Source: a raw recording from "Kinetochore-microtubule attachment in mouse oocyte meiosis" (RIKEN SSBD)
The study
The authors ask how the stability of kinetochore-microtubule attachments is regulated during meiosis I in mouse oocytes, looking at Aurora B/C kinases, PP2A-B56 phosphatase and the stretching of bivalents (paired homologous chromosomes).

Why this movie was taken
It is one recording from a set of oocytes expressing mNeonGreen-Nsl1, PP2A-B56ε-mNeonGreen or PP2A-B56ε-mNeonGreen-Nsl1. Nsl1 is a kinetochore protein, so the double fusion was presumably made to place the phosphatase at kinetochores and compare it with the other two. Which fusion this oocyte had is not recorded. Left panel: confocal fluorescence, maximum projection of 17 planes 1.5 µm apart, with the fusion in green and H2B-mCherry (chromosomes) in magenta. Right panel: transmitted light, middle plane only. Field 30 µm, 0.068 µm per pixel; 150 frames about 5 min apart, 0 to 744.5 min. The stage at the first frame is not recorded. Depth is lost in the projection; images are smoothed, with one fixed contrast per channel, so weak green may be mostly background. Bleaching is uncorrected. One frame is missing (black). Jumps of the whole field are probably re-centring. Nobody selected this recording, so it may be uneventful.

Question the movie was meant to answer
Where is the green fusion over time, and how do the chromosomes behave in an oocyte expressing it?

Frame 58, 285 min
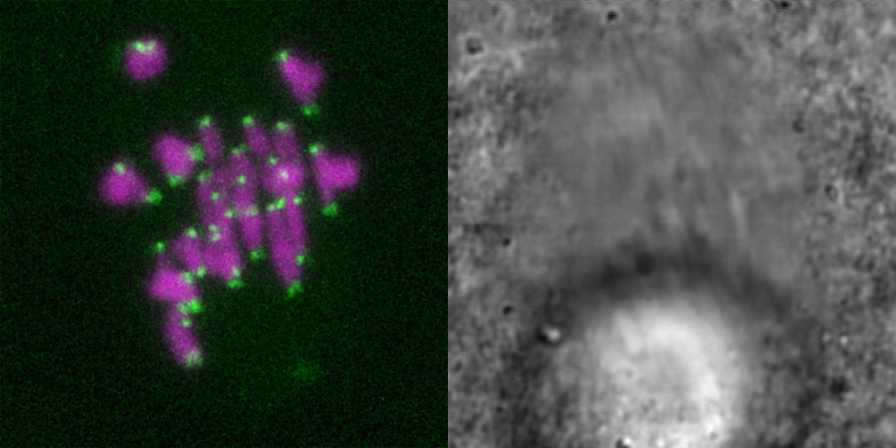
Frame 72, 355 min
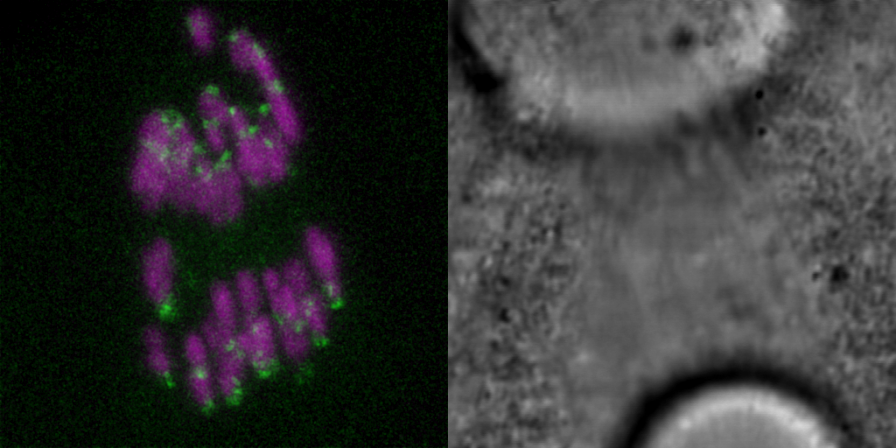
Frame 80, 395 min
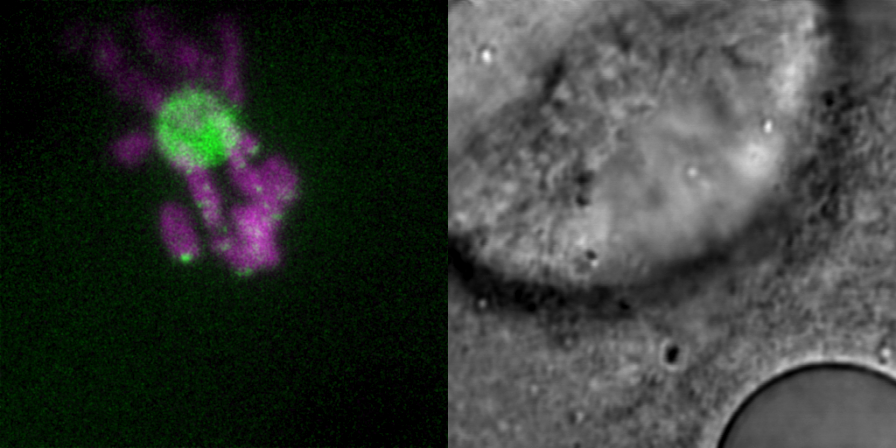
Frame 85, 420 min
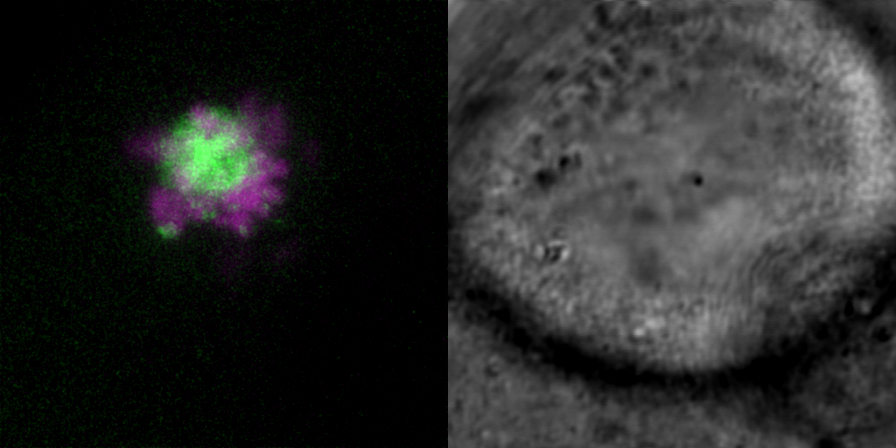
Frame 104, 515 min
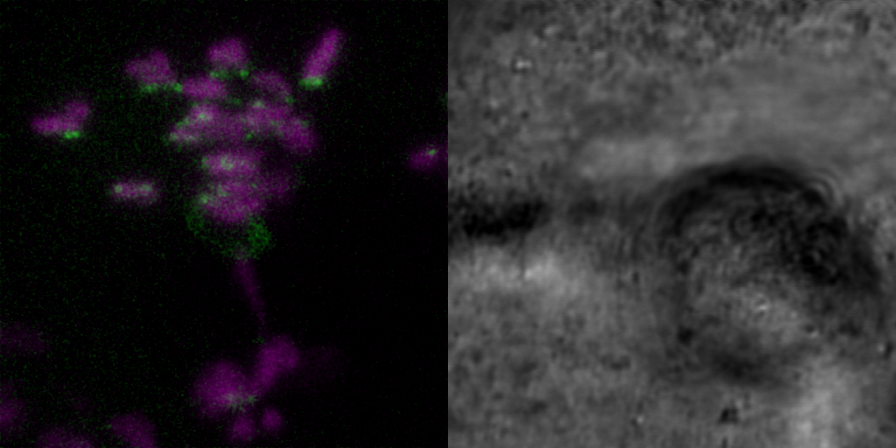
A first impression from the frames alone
The fusion loads onto the anaphase I midzone within one frame interval. At 355 min the homologues are already apart, with no band between them. At 360 min a broken, beaded band of fusion crosses the whole midzone, and by 380 to 400 min it is a compact plate brighter than any kinetochore. In other cells PP2A-B56 joins the central spindle at anaphase, and an inner kinetochore-bridge protein such as Nsl1 is not expected there. The step-like arrival after separation suggests a switch, perhaps a fall in Cdk1 activity exposing a binding site. It is inferred, not shown, that this oocyte carries a B56ε-containing fusion. The beaded start could mean loading on separate microtubule bundles.

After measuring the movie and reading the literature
Kinetochore fusion jumps to one oocyte's midzone
In 1 of 4 recorded mouse egg cells, a glowing chromosome-attachment fusion built a beaded band, then a plate, across the middle of the spindle within about five minutes of chromosome separation; a second cell gained looser clusters there, and which fusion each cell carried is not known.

The deciding facts are missing: these files do not say which fusion each oocyte carried, and no microtubule marker or Cdk1 test exists. What follows separates what was seen from what is guessed.

Seen, in 1 of 4 oocytes: when homologues part, a central spindle forms between them, and in L7 the green fusion appears there abruptly. At 355 min the sets are 12 µm apart and the gap holds only spindle haze with no midzone peak. Five minutes later, with the sets no farther apart, a beaded line crosses the gap, its best bead reaching 0.8 of a metaphase kinetochore. By 370 min it is a plate about 7.5 µm long, and its integrated signal grows about four-fold by 410 min, approximately, as it rounds up and tilts; late frames saturate. It outshines every kinetochore only from about 385 min, when kinetochores have dimmed. Projection and smoothing can blur its shape but cannot create a one-frame step at a chromatin minimum.

The sisters divide. L12 gains four bright clusters within one 10 min step, but 6-10 µm to the side of an uncertain axis rather than as a band. L2 has an empty, flat midzone in two frames; tiny foci lie at the equatorial level at the image edge, which may count against a clean absence. L6 has no band at early separation, is then poorly framed, and later shows a bright off-axis blob.

L7 and L12 also share weak nuclear kinetochore signal and more arm green in metaphase; L2 and L6 show the reverse. Two fusions are listed in the sister file names, so the simplest guess, at 55-60%, is that L7 and L12 carry B56ε and that B56 draws the fusion to the midzone. But there are two cells per class; expression timing, bleed-through and display clipping could each contribute, and the arm measure runs the other way before nuclear breakdown. The strongest band is also in the least normal anaphase. Nsl1 itself, following Ndc80 and Prc1, remains a real rival, and so does over-expression.

The Cdk1 switch and bundle-by-bundle loading are untested.

The nearest paper opened shows B56 on the anaphase I central spindle of worm oocytes, and a review already proposes a handover from BubR1 to KIF4A at anaphase. What could be new is limited to the mouse oocyte, the anchored fusion and the step-like timing. The source paper's text and Figure S5E were not seen, so even that is open. Unblinding the labels of the whole set would be the first test.

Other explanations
1. The Nsl1 side, through the Mis12/Ndc80 complex and perhaps Prc1, brings it. For: every fusion named in the sister files contains Nsl1; mouse oocyte Prc1 is at kinetochores through Ndc80 and goes to the midzone at anaphase I; L2 equatorial edge foci and the L6 blob. Against: flat L2 midzone in 2 frames, but only if L2 is Nsl1 alone. About 20%.
2. Over-expression, clumping or trapping at the midzone, with dose rather than construct separating the movies. For: L12 clusters are irregular and lateral; the pre-breakdown signal differs with time. Against: L7 forms an ordered line exactly between the sets in one frame. About 15%.
3. Abnormal anaphase: in L7 the sets stay only 10-12 µm apart at frames 72-73, against 20-27 µm in L2 and 24 µm in L12, and arms stay close to the plate. The strongest band is thus in the least normal division. Against: L12 has clusters with well separated sets. About 7%.
4. Imaging artefact. Against: peak where chromatin is at a minimum, fixed within-movie contrast, one-frame step. Below 2%.
5. Kinetochore material relocating. Kinetochores dim in L7, but also in L2 (231, 178, 89) without a band; dimming alone does not support transfer.

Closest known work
Nearest opened: PMC7787666. In C. elegans oocytes B56α/PPTR-1 is exclusively on the central spindle in anaphase I, and B56γ/PPTR-2 there and on chromosomes; both need the BUB-1 LxxIxE motif. Same: B56 at the anaphase I midzone of an oocyte. Differs: holocentric chromosomes, B56 expressed without a kinetochore anchor, already between homologues in metaphase. Left as new: only the mouse oocyte, a kinetochore-anchored fusion, and the 5 min step in one cell, if the fusion has B56.
PMC7253481 (opened): Prc1 moves to the anaphase I midzone in mouse oocytes; supports rival 1.
PMC12357305 (opened): review already proposing a B56 handover from BubR1 at kinetochores to KIF4A at anaphase.
PMC7108865 (opened at passages): cites the KIF4A-B56 complex at the anaphase central spindle.
PMC4274259 (Bastos 2014, not openable; title): KIF4A and PP2A-B56 at the mitotic central spindle.
PMC7072534 (opened at passages), PMC5268449 and PMC13336412: mouse oocyte B56 review, Kif4, MIS12; the returned passages report no such midzone signal.

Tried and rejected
Whole-frame green threshold could not separate kinetochores from midzone; replaced by boxes, off-chromatin objects and axial profiles. Half-maximum segmentation fails on the beaded frames 73-74, so growth is taken from frame 75. My first report counted L12 as a repeat and put the split at 70%; position along and across the axis shows lateral clusters rather than a band, so both were lowered. It also used L6 frame 28 as weak negative evidence: the profile there splits a single visible set and cannot be scored. A later check of L2 frames 58-67 added no midbody structure clearly in view. Pole spots before anaphase were not quantified. Searches for mouse oocyte B56 or Mis12-complex at the midzone found none.

